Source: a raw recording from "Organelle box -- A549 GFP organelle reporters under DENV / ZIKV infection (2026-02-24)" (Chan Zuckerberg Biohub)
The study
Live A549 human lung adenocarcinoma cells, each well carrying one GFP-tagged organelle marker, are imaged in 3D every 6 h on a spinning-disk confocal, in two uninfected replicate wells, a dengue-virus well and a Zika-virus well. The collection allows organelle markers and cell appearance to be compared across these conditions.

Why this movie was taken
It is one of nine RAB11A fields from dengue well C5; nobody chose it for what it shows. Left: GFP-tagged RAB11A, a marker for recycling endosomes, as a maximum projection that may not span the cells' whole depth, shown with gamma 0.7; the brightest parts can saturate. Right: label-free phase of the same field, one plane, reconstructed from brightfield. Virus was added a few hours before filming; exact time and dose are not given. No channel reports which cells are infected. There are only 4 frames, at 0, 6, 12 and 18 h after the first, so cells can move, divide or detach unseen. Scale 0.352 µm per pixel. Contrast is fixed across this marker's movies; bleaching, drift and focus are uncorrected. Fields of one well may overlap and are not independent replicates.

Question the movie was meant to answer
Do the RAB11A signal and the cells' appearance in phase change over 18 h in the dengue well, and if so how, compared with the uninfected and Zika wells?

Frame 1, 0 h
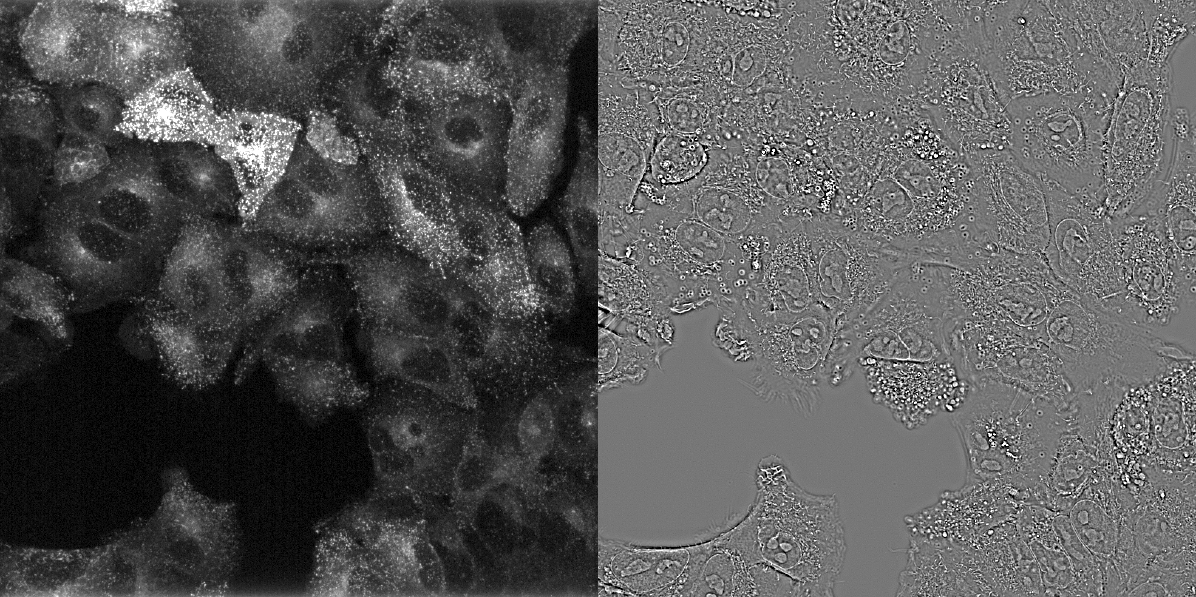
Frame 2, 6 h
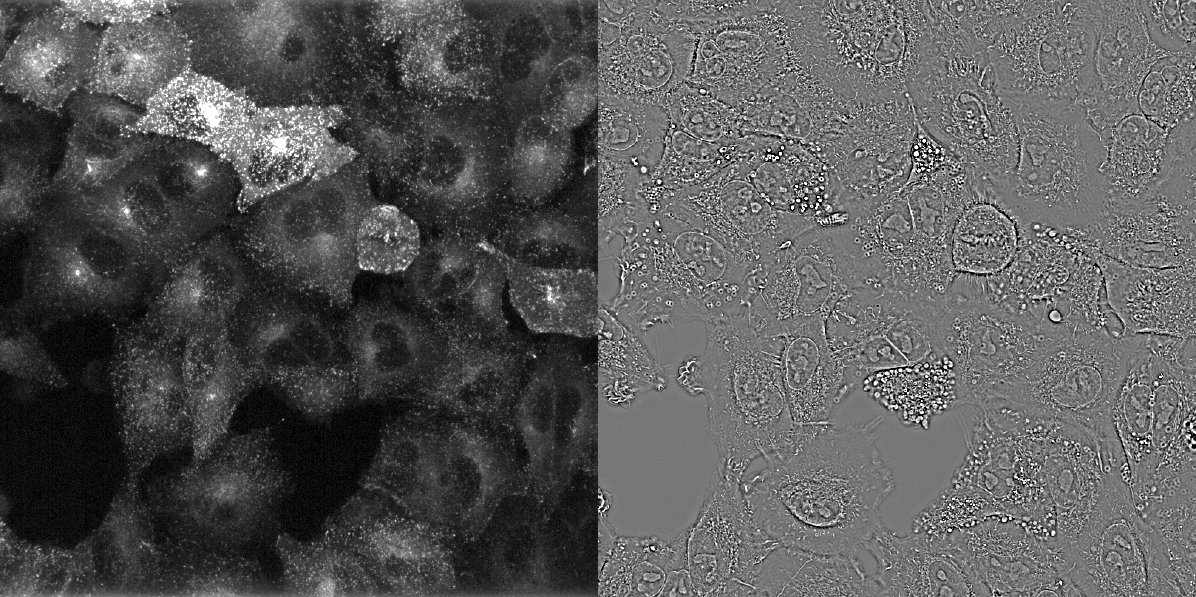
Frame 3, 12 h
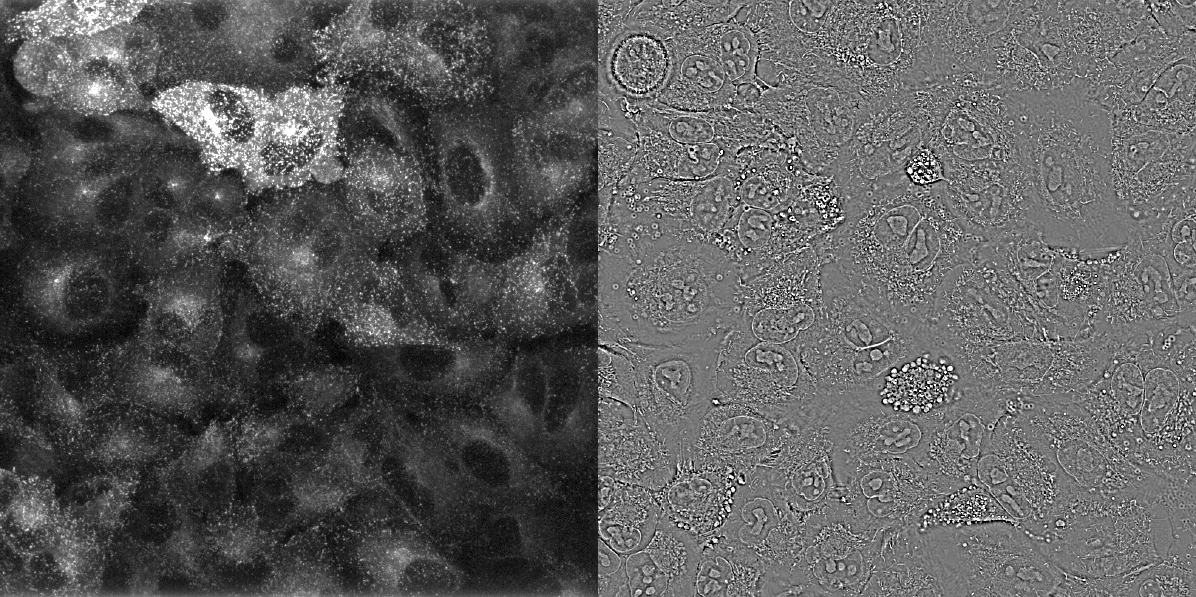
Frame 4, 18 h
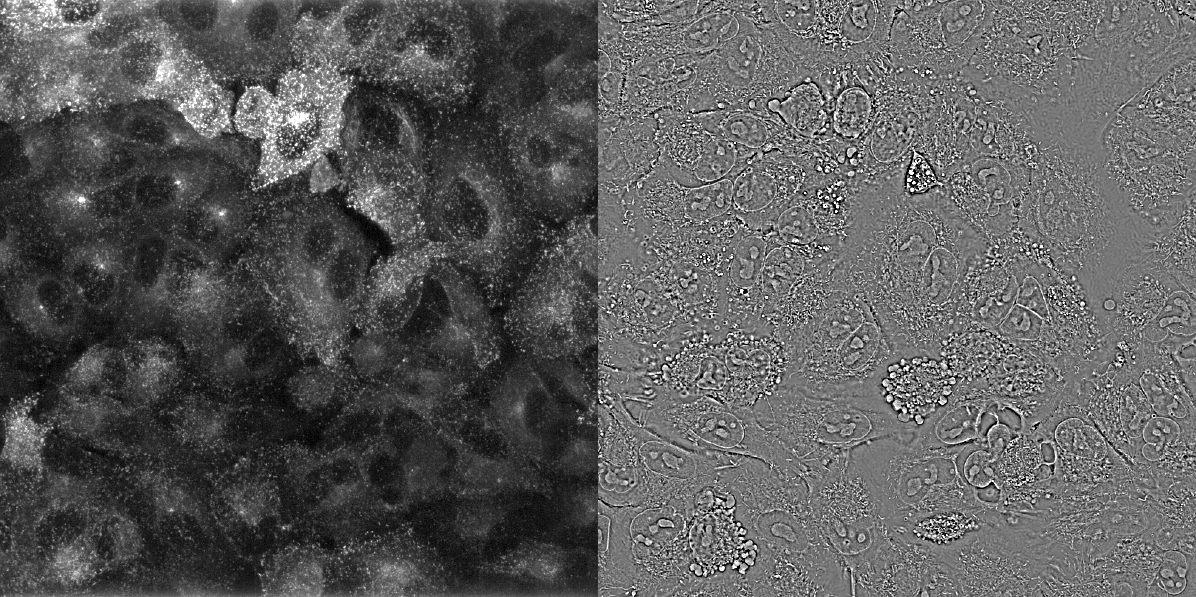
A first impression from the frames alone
Clear, sharply bounded spaces surround a granular body and press on neighbouring nuclei. Frames: at 18 h phase shows several clear, lobed spaces around a granular body, with rounded or indented nuclei beside them, in a place that looked ordinary at 12 h. The spaces hold little RAB11A. Established: entosis gives a vacuole around an inner cell and a crescent-shaped host nucleus; Zika can cause ER-derived vacuolation. Inference: this could be engulfment, macropinocytic or endolysosomal swelling, ER vacuoles, or fluid between overlapping cells. Little RAB11A argues weakly against swollen recycling endosomes, because a projection can hide a thin labelled rim. The notes report similar spaces in both Zika fields and not clearly in the two uninfected fields, but there are too few wells to link them to virus.

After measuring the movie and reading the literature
Clear fluid-like pockets beside misshapen nuclei in one field
At one site in one dengue-exposed lung-cell field, at least four sharply edged, fluid-like pockets surround a granular body with two misshapen nuclei at 18 h; a similar look was seen in two of two Zika-exposed fields and in neither of two uninfected fields, but whether these are gaps between cells, vacuoles or one cell inside another is untested.

What could not be tested comes first. No z-stack, membrane, ER, lysosome, fluid or viral label was available, so the mechanism and infection are untested. Shrinkage of the cell, which I first favoured, was tested and is not supported.

What is seen: at one site, in 1 of 4 frames (18 h), a granular body is surrounded by at least four clear, sharply edged pockets, and two nuclei beside it are rounded or crescent-shaped. Smooth cores measure 15-28 um2. All four have a dark band inside a bright ridge, the reverse of three of three dense rounded cells, so they read as low-density, fluid-like spaces. A stricter rim test passes two of four. At 12 h about the same place held two nuclei and granular cytoplasm without pockets.

RAB11A in the pockets (36-60) is close to that in nuclei (35-48), below cytoplasm (98-118) and above empty ground (9). Three of four pockets lack a distinct labelled ridge. This makes swollen recycling endosomes unlikely but separates none of the main explanations. The GFP projection can hide thin rims and layers; it cannot create pockets seen in single-plane phase, though phase reconstruction may exaggerate their edges.

Hand outlines of the granular body fell from 324 to 187 um2. Against contraction, its mean GFP did not rise (113 to 100), summed GFP halved and a leaky automatic area rose in 12 of 12 settings. One of two nuclei kept its area and one did not, so cell identity is uncertain.

I put fluid gaps between cells at about 40%, intracellular vacuoles at 35%, cell-in-cell at 18% and endosomes or artefact at the rest. The closed, lobed walls favour vacuoles; similar Zika spaces joining ground between cells favour gaps; crescent nuclei fit entosis.

By eye, a similar look occurs in one of two dengue fields, two of two Zika fields and neither of two uninfected fields. Shuffled scoring gave nine of nine clear cases in ZIKV_4, but was not truly blind and missed the index pockets. The dengue fields are more crowded than controls (cell-free 0.015-0.017 against 0.080-0.097), yet DENV_6 lacks pockets and Zika fields are no more crowded than controls. With one well per virus, a virus link is only suggestive.

The record has no paper. The nearest work opened is Zika vacuolation in neural progenitors and dengue vacuolation in monocytes. Only this arrangement, at one site in dengue-exposed A549, is left as new. The archive's 3D phase volume and predicted membrane channel could decide.

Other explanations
1. Large vacuoles inside a cell, ER-derived (paraptosis-like) or macropinocytic/endolysosomal: about 35%. For: closed lobed walls, low density, GFP as low as nuclei (which also have cytoplasm above or below), misshapen nuclei, no need for shrinkage; Zika vacuolation in other cells, macropinocytic vacuoles in drug-treated A549. Against: few, large and only peripheral; no organelle or fluid marker.
2. Cell-in-cell (entosis or engulfment): about 18%. For: crescent nucleus and space around an inner body are the recognised signs. Against: the two distorted nuclei probably correspond to the pair at 12 h and seem to belong to the granular body; no complete enclosing rim in RAB11A. The identity link is weak, as one of two nuclei changed area by 40%, and the nucleus at (425,358) could belong to a host.
3. Swollen recycling endosomes: about 3%. No distinct labelled ridge at 3 of 4 pockets; the lower pocket has a slight one, and a projection can hide a thin rim.
4. Focus, projection or reconstruction artefact: about 4%. The phase panel is one plane, so the projection cannot make the phase pockets; high-pass reconstruction could exaggerate rims. Pockets also coincide with dim GFP, a separate channel.
Virus link: suggestive only. It is 1 of 2 dengue, 2 of 2 Zika and 0 of 2 uninfected fields, one well per virus, with no uninfected field as crowded as DENV_7.

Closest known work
Nearest opened: PMC9555206, Zika vacuoles in neural progenitors by electron microscopy; it cites ER-derived vacuoles in Zika-infected HeLa, fibroblasts and astrocytes. Same: clear spaces after flavivirus. Differs: virus, cell type, scale, infection shown.
PMC8121593 (opened): dengue vacuolation of blood monocytes, 82.5% against 24.1% mock at 24 h. Same virus; differs in cell type and in stained-smear cytoplasmic vacuoles.
PMC7508361 (opened): Zika in myoblasts, vacuolation, ER dilatation and nuclear alterations at 48 h. Differs: cell type, virus, time.
PMC9267113 (opened): A549 macropinocytic vacuoles after Jaspine B. Same cell line; cause is a drug.
PMC10907354 (opened): entosis review, crescent host nucleus and large vacuole. No virus in the passages read.
PMC9431523 (opened): Zika-infected A549 change shape and detach, impedance and light microscopy. No such pockets in the passages read.
PMC5470047 (Monel 2017, Zika massive vacuolization): tried, not in the open collection; known only through citing papers.
Left as new: only this arrangement at one site in dengue-exposed A549, mechanism unknown.

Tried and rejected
Shrinking cell as the headline: withdrawn. Hand outlines fell 42%, but mean GFP did not rise (113 to 100), summed GFP halved and automatic texture area rose in 12 of 12 settings.
Blebs or hyaline protrusions: rejected, edge order is opposite to 3 of 3 dense rounded cells.
Automatic counts as a virus-effect measure: rejected; loose settings count granules, nuclei and edges, also in controls, and miss the index pockets; strict ones find only the index site; the dark-rim test passes 2 of 4 index pockets.
RAB11A dimness as a discriminator: rejected; pockets are nearly as dim as nuclei and above empty ground, which fits all main explanations.
Crowding as the sole cause: not supported, as DENV_6 is as crowded without it.
A check crashed partway; its core-area part was redone in a check.

